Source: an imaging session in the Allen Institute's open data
# Inhibition between the flashes: ramping interneurons at the top of visual cortex, in a mouse that answers with its legs

In this patch of mouse visual cortex, half of the inhibitory neurons grow more active when the screen stays blank. They dominate the top tenth of a millimetre, respond little to a repeated picture, and climb whenever pictures fail to arrive. Their activity between flashes also depends on which picture is being repeated. One of eight pictures holds them nearly as active as a missing flash does, for as long as it keeps repeating.

The mouse holds a second surprise. By its score it detected only 39% of the picture changes it was trained to report. Yet it braked sharply on most of the changes it supposedly missed. Its inhibitory cells signalled a change about a tenth of a second before its legs did, and just as strongly when it ran on.

## The circuit and the experiment

Cortical inhibition comes from several families of neurons. Parvalbumin cells restrain the cell bodies of excitatory neurons, and somatostatin cells restrain their dendrites. VIP cells mainly inhibit other interneurons, especially somatostatin cells, which inhibit them in return. Neurogliaform cells, common in layer 1, spread slow inhibition through the surrounding tissue. In this mouse the calcium indicator jGCaMP8s was targeted to all inhibitory neurons. The recording therefore shows the families working together, but cannot say which cell belongs to which.

The session followed 551 cells in primary visual cortex of a six-month-old male. They lay in eight stacked planes, 400 µm wide and 34 to 300 µm deep, spanning roughly layers 1 to 3. Each plane was imaged about 11 times a second.

For an hour the head-fixed mouse, free to run on a disc, watched a natural picture from its training set flash for 0.25 s every 0.75 s. Occasionally the picture changed, and a lick within about 0.75 s earned water. Licking too early postponed the change, which happened on 68% of trials. On 199 occasions a flash was left out. Five minutes of grey screen came before and after the task, and a short film ended the session.

Activity is given as percent change in fluorescence, or in units of each cell's standard deviation (SD) during the task. Fluorescence outlasts the spikes that cause it, and "inferred firing" is an approximate estimate with that lag removed. In the figures, grey bars mark flashes, and bands and error bars are standard errors.

## Cells that ramp through a blank dominate near the surface

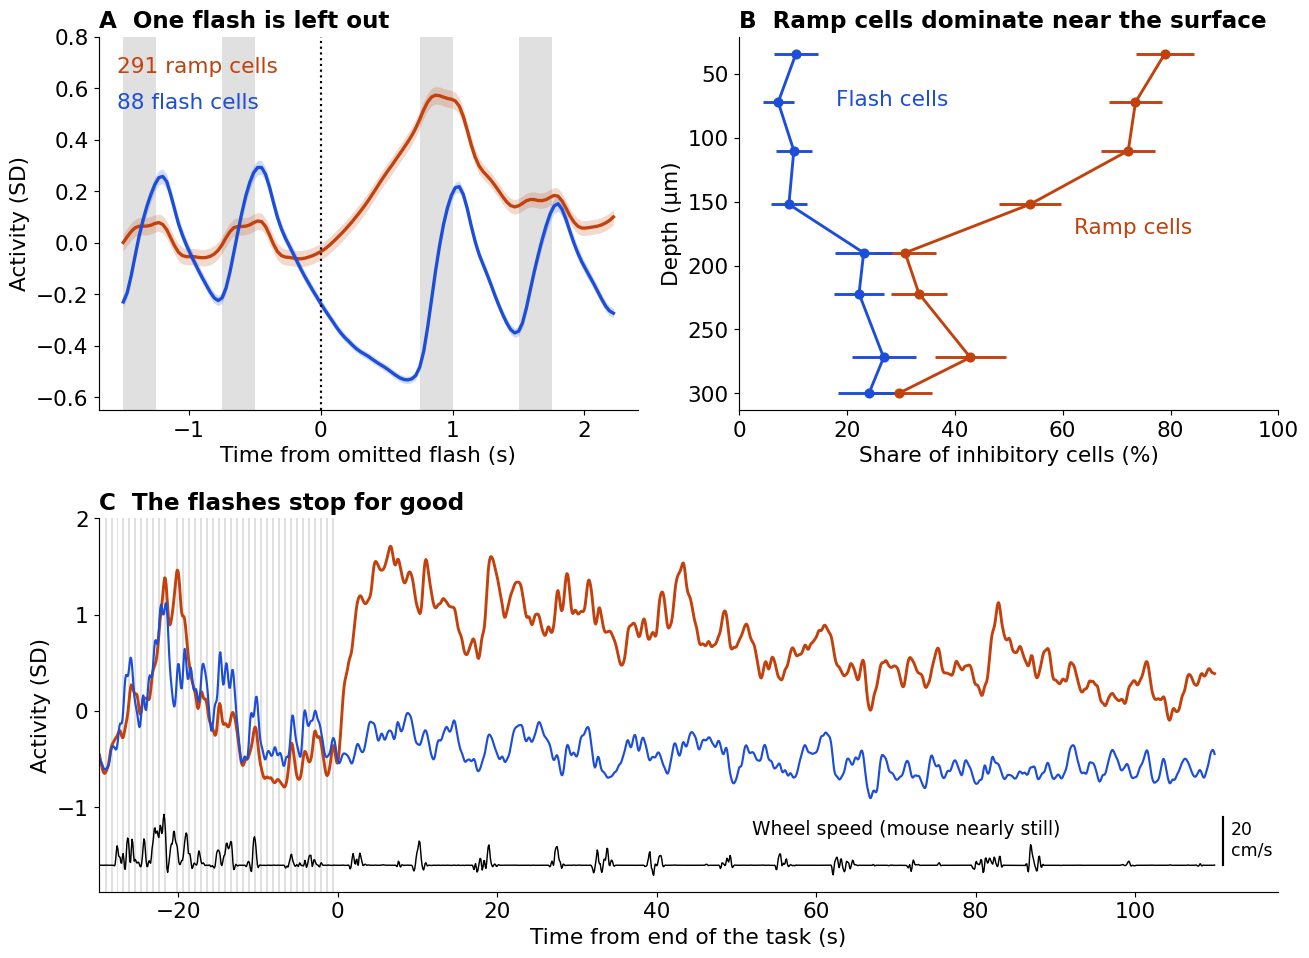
A missing flash divides the population. In 291 cells (53%), here called ramp cells, activity rises through the blank, by 0.42 SD on average or about 6% in fluorescence. In 88 cells (16%), here called flash cells, it sinks. Flash cells brighten by about 7% to every ordinary flash and fade when it fails to come. The remaining cells lie between these two ends of a continuum. Each cell keeps its place: responses to alternate omissions correlate at 0.97 across cells.

The balance shifts steeply with depth. Ramp cells make up 74% of the inhibitory cells at 110 µm and above, but 34% at 190 µm and below. Flash cells go from 9% to 24%. The gradient holds among cells of similar signal quality, and the ramp is nearly as large in a still mouse (0.38 SD) as in a running one (0.46 SD).

The ramp belongs to the cell bodies, where it is more than twice as large as in the neuropil, the surrounding mesh of axons and dendrites. The small bump that ramp cells show at each flash is more doubtful. It exceeds that of the neuropil in only 20% of them, against 93% of flash cells, so much of it may be light from neighbouring fibres.

Ramping during omissions of familiar pictures is known in VIP cells (Garrett et al., 2020, eLife). What stands out here is its reach, which includes 79% of the cells at 34 µm. Layer 1 is known to hold mostly interneurons of other kinds, so the ramp probably extends well beyond the VIP family. The flash cells are plausibly parvalbumin and somatostatin cells driven by local excitation.

## The ramp looks like a release, and it outlasts the task

A cell that reported a broken prediction should react after the expected flash fails to appear. Ramp cells start earlier. Their inferred firing begins to climb roughly 0.3 s before the flash is due, and their fluorescence rises through that moment without a kink. An ordinary flash cuts the climb short, and an omission lets it continue.

The end of the task shows how far it can go. When the flashes stopped for good, the ramp cells' inferred firing rose within a second to about its omission rate and stayed high, while their fluorescence went on rising for six seconds. Their average over ten seconds jumped by 1.8 SD, about 25% in fluorescence. This step, from an unusually low start, was larger than any during the task, although a brief burst 20 s earlier reached a similar height. The mouse was nearly still, below 1 cm/s before and after. The surge faded over about two minutes, and flash cells took little part in it.

Cells with larger omission ramps had larger surges (rank correlation 0.44). An hour earlier, they had also tended to lose the most activity when the flashes began (0.64).

The probable mechanism is that each flash suppresses these cells, perhaps through the flash cells, and that they recover when left alone. Other work supports this reading. Visual cortical firing ramps without interruption through omissions (Nitzan and Buzsáki, 2025, Science Advances), and ramps occur even in naive mice (Huang et al., 2026, Science Advances).

As release predicts, steady grey kept ramp cells brighter than their task average: by 8% before the task, when the mouse ran hard, and by 6% in the last four minutes of grey, when it rested. The first ten seconds of the surge reached about 17%. That overshoot happened once, and may reflect rebound or arousal at the end of the task.

## One picture raises the standing level of inhibitory activity

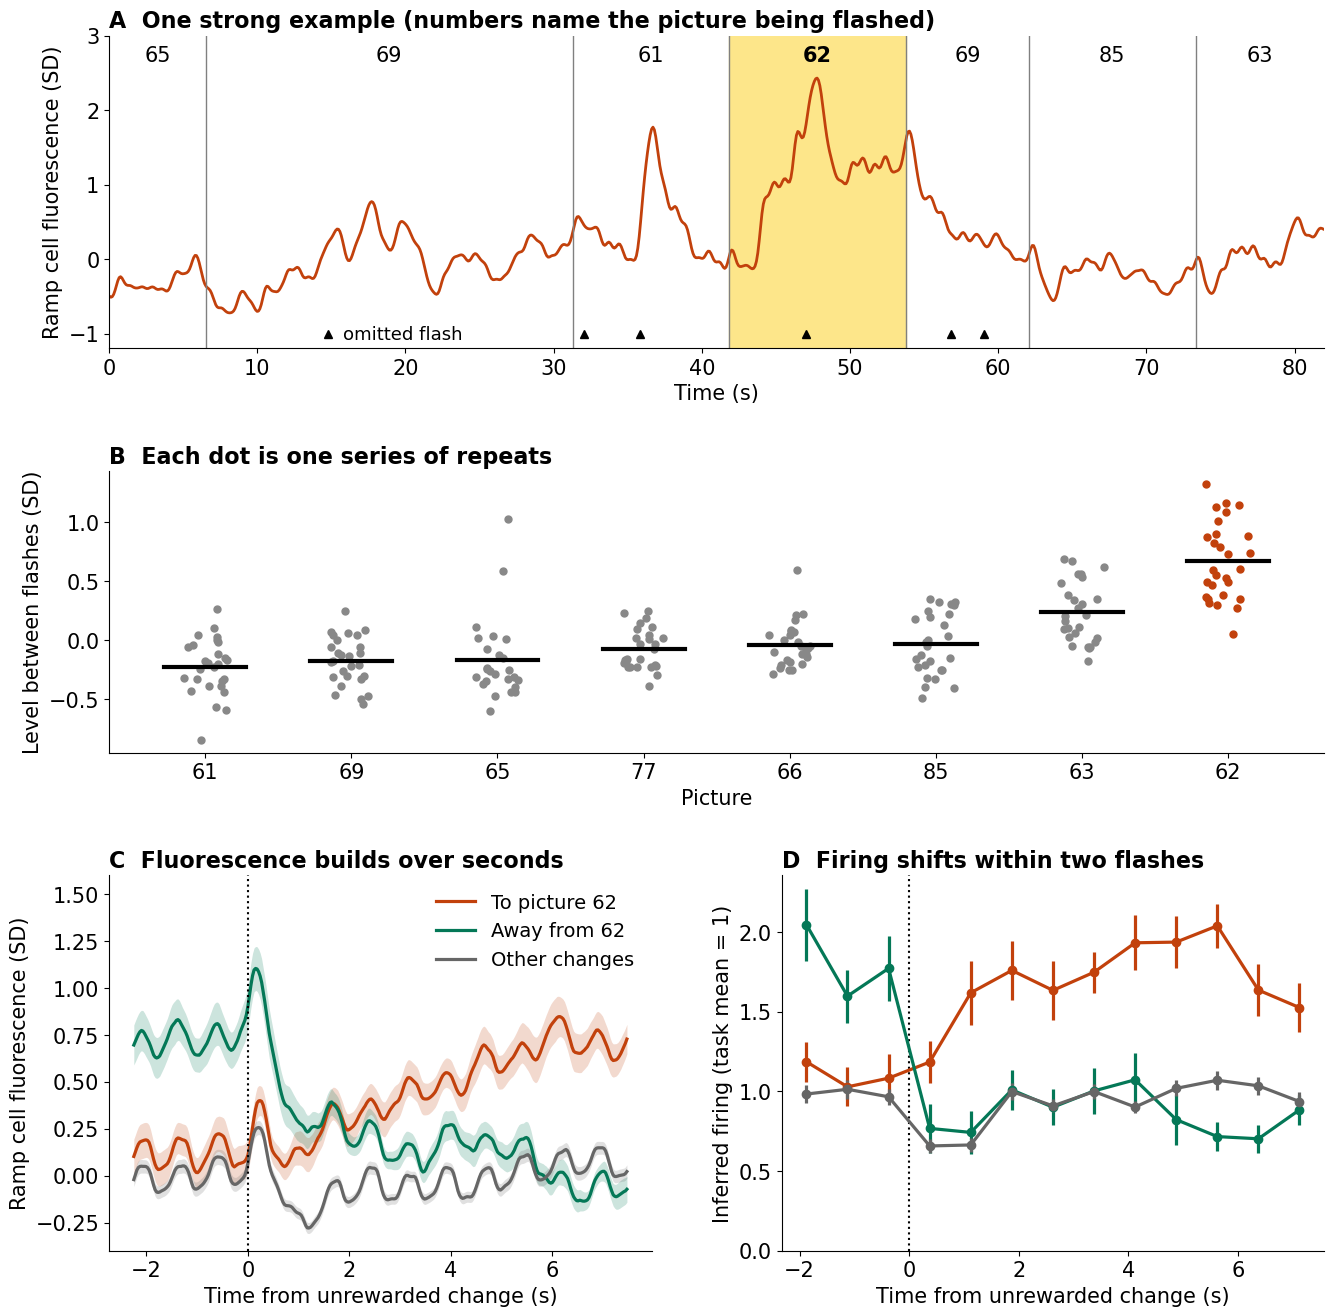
The level to which ramp cells return between flashes depends on the picture. During repeats of the picture numbered 62 in the Allen set, they sat 0.71 SD higher than during the other seven, about 10% in fluorescence. Their inferred firing was 1.8 times that during other pictures, close to the 2.1 times reached in an omission.

The preference is widely shared. This picture gave the highest level in 207 of the 291 ramp cells. In the whole population it raised 365 cells and lowered 39. The lift averaged 0.62 SD down to 222 µm and only 0.21 SD deeper. Across some 200 series of repeats, all taken while the mouse ran, picture identity explained 59% of the variance in the ramp cells' level. Shuffled labels never explained more than 14%.

In fluorescence the plateau builds slowly. Compared with other pictures, the excess was 0.17 SD after the first flash, 0.42 SD after the second and 0.75 SD after the eighth, some six seconds in. Much of this slowness is probably accumulating calcium. The excess in inferred firing was complete by the second flash, and vanished with the first flash of another picture.

Running does not explain the plateau, since the mouse averaged 30 cm/s with this picture and 25 to 32 cm/s with the others. Nor does slow drift, since the effect appeared in both halves of the task (0.64 and 0.81 SD). It was more than twice as large in cell bodies as in neuropil.

One guess is that picture 62 offers little contrast in the part of the visual field this patch sees, and so suppresses the ramp cells only weakly. VIP cells are known to favour low contrast, and somatostatin cells high contrast (Millman et al., 2020, eLife). In agreement, picture 62 brightened flash cells least, and the cells it lifted most tended to have larger omission ramps (0.44).

Against this guess, three other pictures evoked as little inferred firing in flash cells without raising a plateau. Picture 63 drove the flash cells strongly and still produced the second-highest level. Weak drive to flash cells is therefore not enough. The pictures were not available for inspection, so the responsible feature is unknown.

Whatever its source, the effect means that the grey gap is not a neutral baseline. The population's activity at the end of a gap identified the current picture 99% of the time in held-out series, where chance is one in eight. Much of that is lingering calcium. Late in an omission, fluorescence still identified the picture 74% of the time, but inferred firing did so only 27% of the time.

## The cells signal a change whether or not the mouse acts

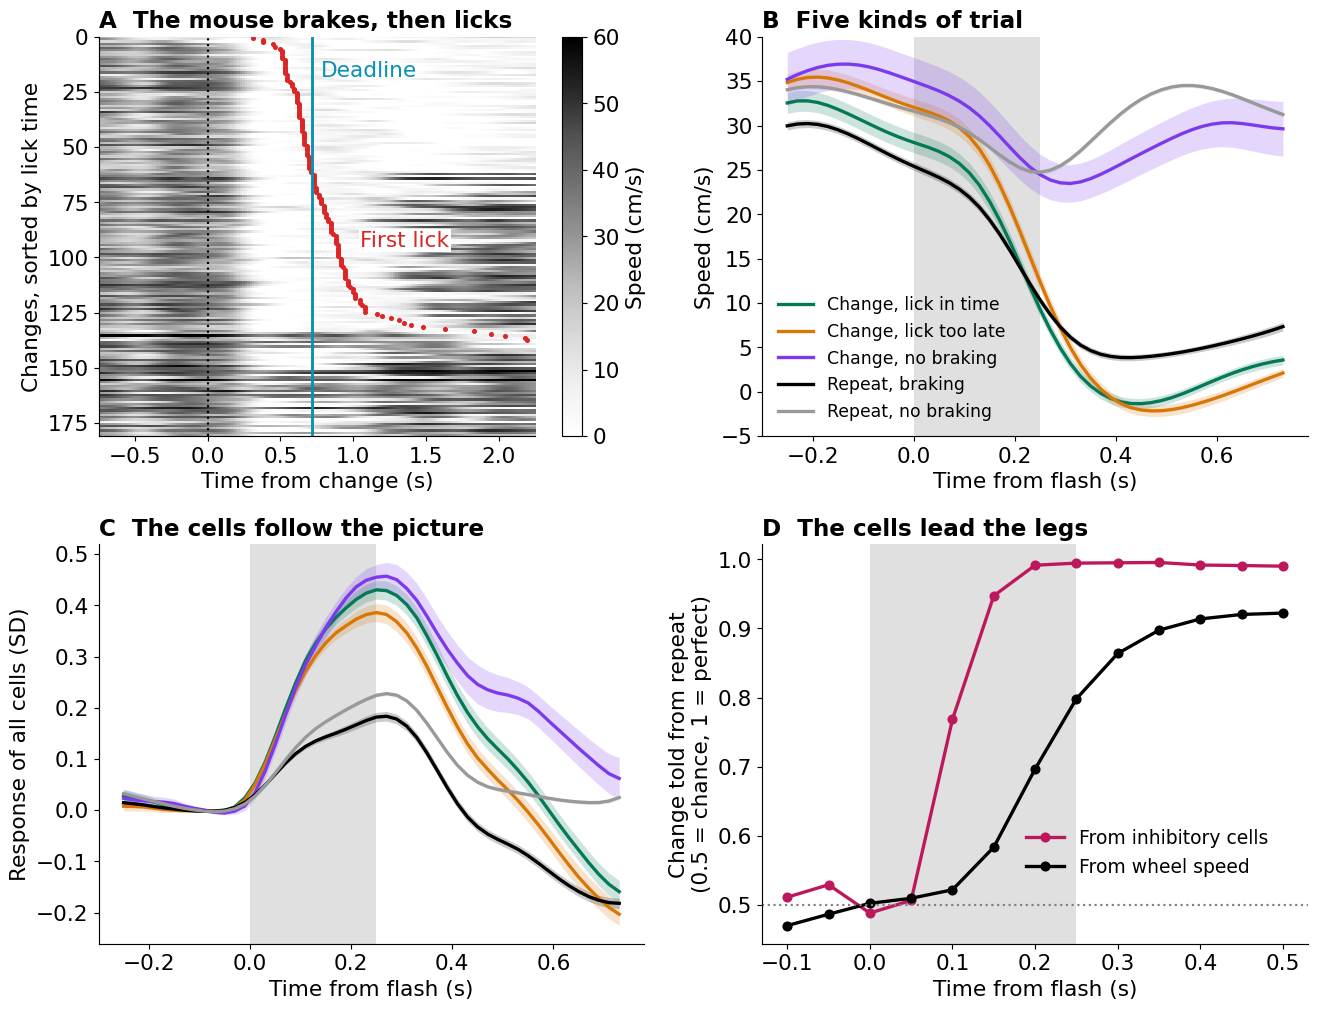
The mouse earned water on 85 of 220 changes, but its running tells a different story. It usually approached a change at over 30 cm/s, and slowed briefly even at ordinary flashes. It braked, losing more than half its speed, on 87% of the changes that found it running, against 17% of ordinary repeats. It braked on 81% of such changes that were scored as misses.

Many misses were simply slow. In 73 of the 135, a lick came after the deadline but within 1.5 s. The first lick arrived at a median of 0.60 s on hits and 0.90 s on these late trials, yet in both cases speed had halved by 0.22 s. The score largely reflects how quickly this mouse got from stopping to licking.

The inhibitory population responded about twice as strongly to a change as to a repeat, 0.36 against 0.19 SD. The response was reliably larger in 228 cells and smaller in two. By 0.15 s the population separated changes from repeats with a held-out score of 0.95, where 0.5 is chance and 1 is perfect. Running speed at that moment scored only 0.58. The signal thus leads the braking and is unlikely to be a product of movement.

This early response does not, however, track the decision. It measured 0.37 SD on hits, 0.35 SD on misses and 0.38 SD on the 24 changes at which the mouse only slowed briefly and ran on. The early change signal could not tell hits from misses (score 0.49). When the mouse braked for a mere repeat, the cells gave a repeat-sized response of 0.16 SD, with no trace of an imagined change.

Activity just before a flash did weakly foretell these false stops (0.64). But running, the current picture and recent task history foretold them better (0.71), and the cells added nothing to that.

The likely mechanism is adaptation. Repetition weakens the inputs carrying one picture, a new picture recruits fresh inputs, and interneurons that pool them report the difference. Whether that report becomes an action appears to be settled elsewhere, or in cells not recorded here.

## A pause makes an old picture look partly new

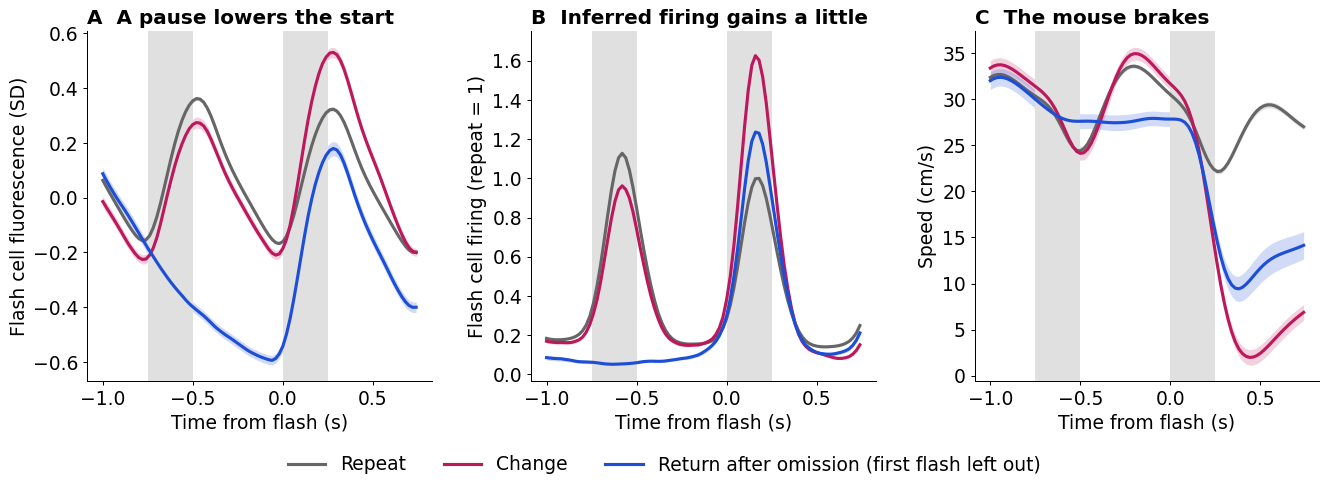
Adaptation predicts a particular mistake. After an omission the inputs have had 1.25 s to recover instead of 0.5 s, so the same picture should return looking somewhat like a change.

The mouse made this mistake. It braked on 66% of 100 such returns. During the omission itself, while the ramp cells were climbing, it braked on only 7%. The stop waits for the picture.

The cells went only part of the way. Flash cells brightened by about 13% to the returning picture, compared with 12% to a real change and 7% to an ordinary repeat. But the pause had let old calcium decay, so they started lower and peaked below an ordinary repeat. Their inferred firing exceeded that to a repeat by about 20%, against about 55% for a real change. A read-out of the whole population, trained only on changes and repeats, placed the returning picture one-third of the way towards a change in inferred firing, and half to two-thirds of the way in fluorescence.

A reasonable guess is that the mouse judges partly by how fresh a picture is. These cells do not seem to make that judgement for it. Among returning pictures, the size of their early change signal did not predict which ones made the mouse brake (0.49).

## Most of the network quiets when the mouse stops to drink

One to three seconds after a reward, 421 cells (76%) were less active than before the change, and only 26 were more active. Among ramp cells, 266 fell and three rose, with an average drop of 0.58 SD. The few activated cells were mostly in the deepest planes, where signals are most contaminated.

This contrasts with mice learning an auditory task, in which reward activates most VIP cells across the cortex (Szadai et al., 2022, eLife). If many ramp cells are VIP cells, that response is absent or masked here, perhaps because the reward is thoroughly expected.

Stopping explains about half of the drop: 17 unrewarded stops of similar length lowered ramp cells by 0.27 SD. After a late, unrewarded lick they dipped too, then recovered as the mouse ran on. Drinking may add something: in a stationary mouse, ramp cells were about 0.3 SD lower just after a reward than long after one. The eight rewards that found the mouse already still produced no clear fall, but the cells were already low. The probable cause is withdrawal of the drive that accompanies running and alert waiting, though an effect of reward itself cannot be excluded.

## Similar partnerships persist on a blank screen

Cells that fluctuated together on the grey screen also fluctuated together from flash to flash, once picture and running effects were set aside. Across pairs of cells in different planes, the two patterns of coupling correlated at 0.57. Shuffling cells within each depth gave at most 0.13. The match remained 0.52 without the fluctuation common to all cells. The pattern is only partly fixed, since the opening and closing grey screens, one spent running and one resting, agreed at only about 0.3.

Shared picture preference mattered much less. Similarity in the flash responses to the eight pictures correlated with grey-screen coupling at only 0.11. Distance mattered little too: mean coupling fell from 0.12 at sideways separations of 30 to 80 µm to 0.09 beyond 200 µm.

The two groups defined by omissions remained visible without any stimulus. Coupling averaged 0.14 among ramp cells, 0.10 among flash cells and 0.05 between the groups. That last value falls to zero when all neuropil light is subtracted, while the other two stay positive. On a blank screen the groups are thus nearly independent, and do not act as a simple seesaw.

What ramp cells share is not simply running speed. The typical ramp cell's correlation with speed was +0.16 in the task and +0.28 on the final grey screen, when the mouse mostly rested. It was −0.10 on the opening grey screen, when the mouse ran 91% of the time.

These partnerships probably reflect cell type, through shared inputs and shared sensitivity to neuromodulators. In other work, an interneuron's molecular identity predicts both its dependence on brain state and its spontaneous correlations (Bugeon et al., 2022, Nature).

## What remains open

This is one session in one mouse, and all the mechanisms above are inferences. No pupil or eye recording was available, so arousal could be judged only from running and licking. A change of arousal or gaze tied to one picture cannot be excluded. The focal planes also drifted by 7 to 14 µm, which weakens comparisons between the start and end of the session.

The measurements suggest two complementary kinds of inhibition in the same column. Flash cells, commoner at depth, follow each picture and its freshness within a fraction of a second. Ramp cells, dominant near the surface, rise when pictures are withheld, and otherwise hold a level that depends on the current picture and on what the mouse is doing. Whether their rise quiets excitatory dendrites or frees them from other interneurons depends on molecular identities that this recording does not reveal.

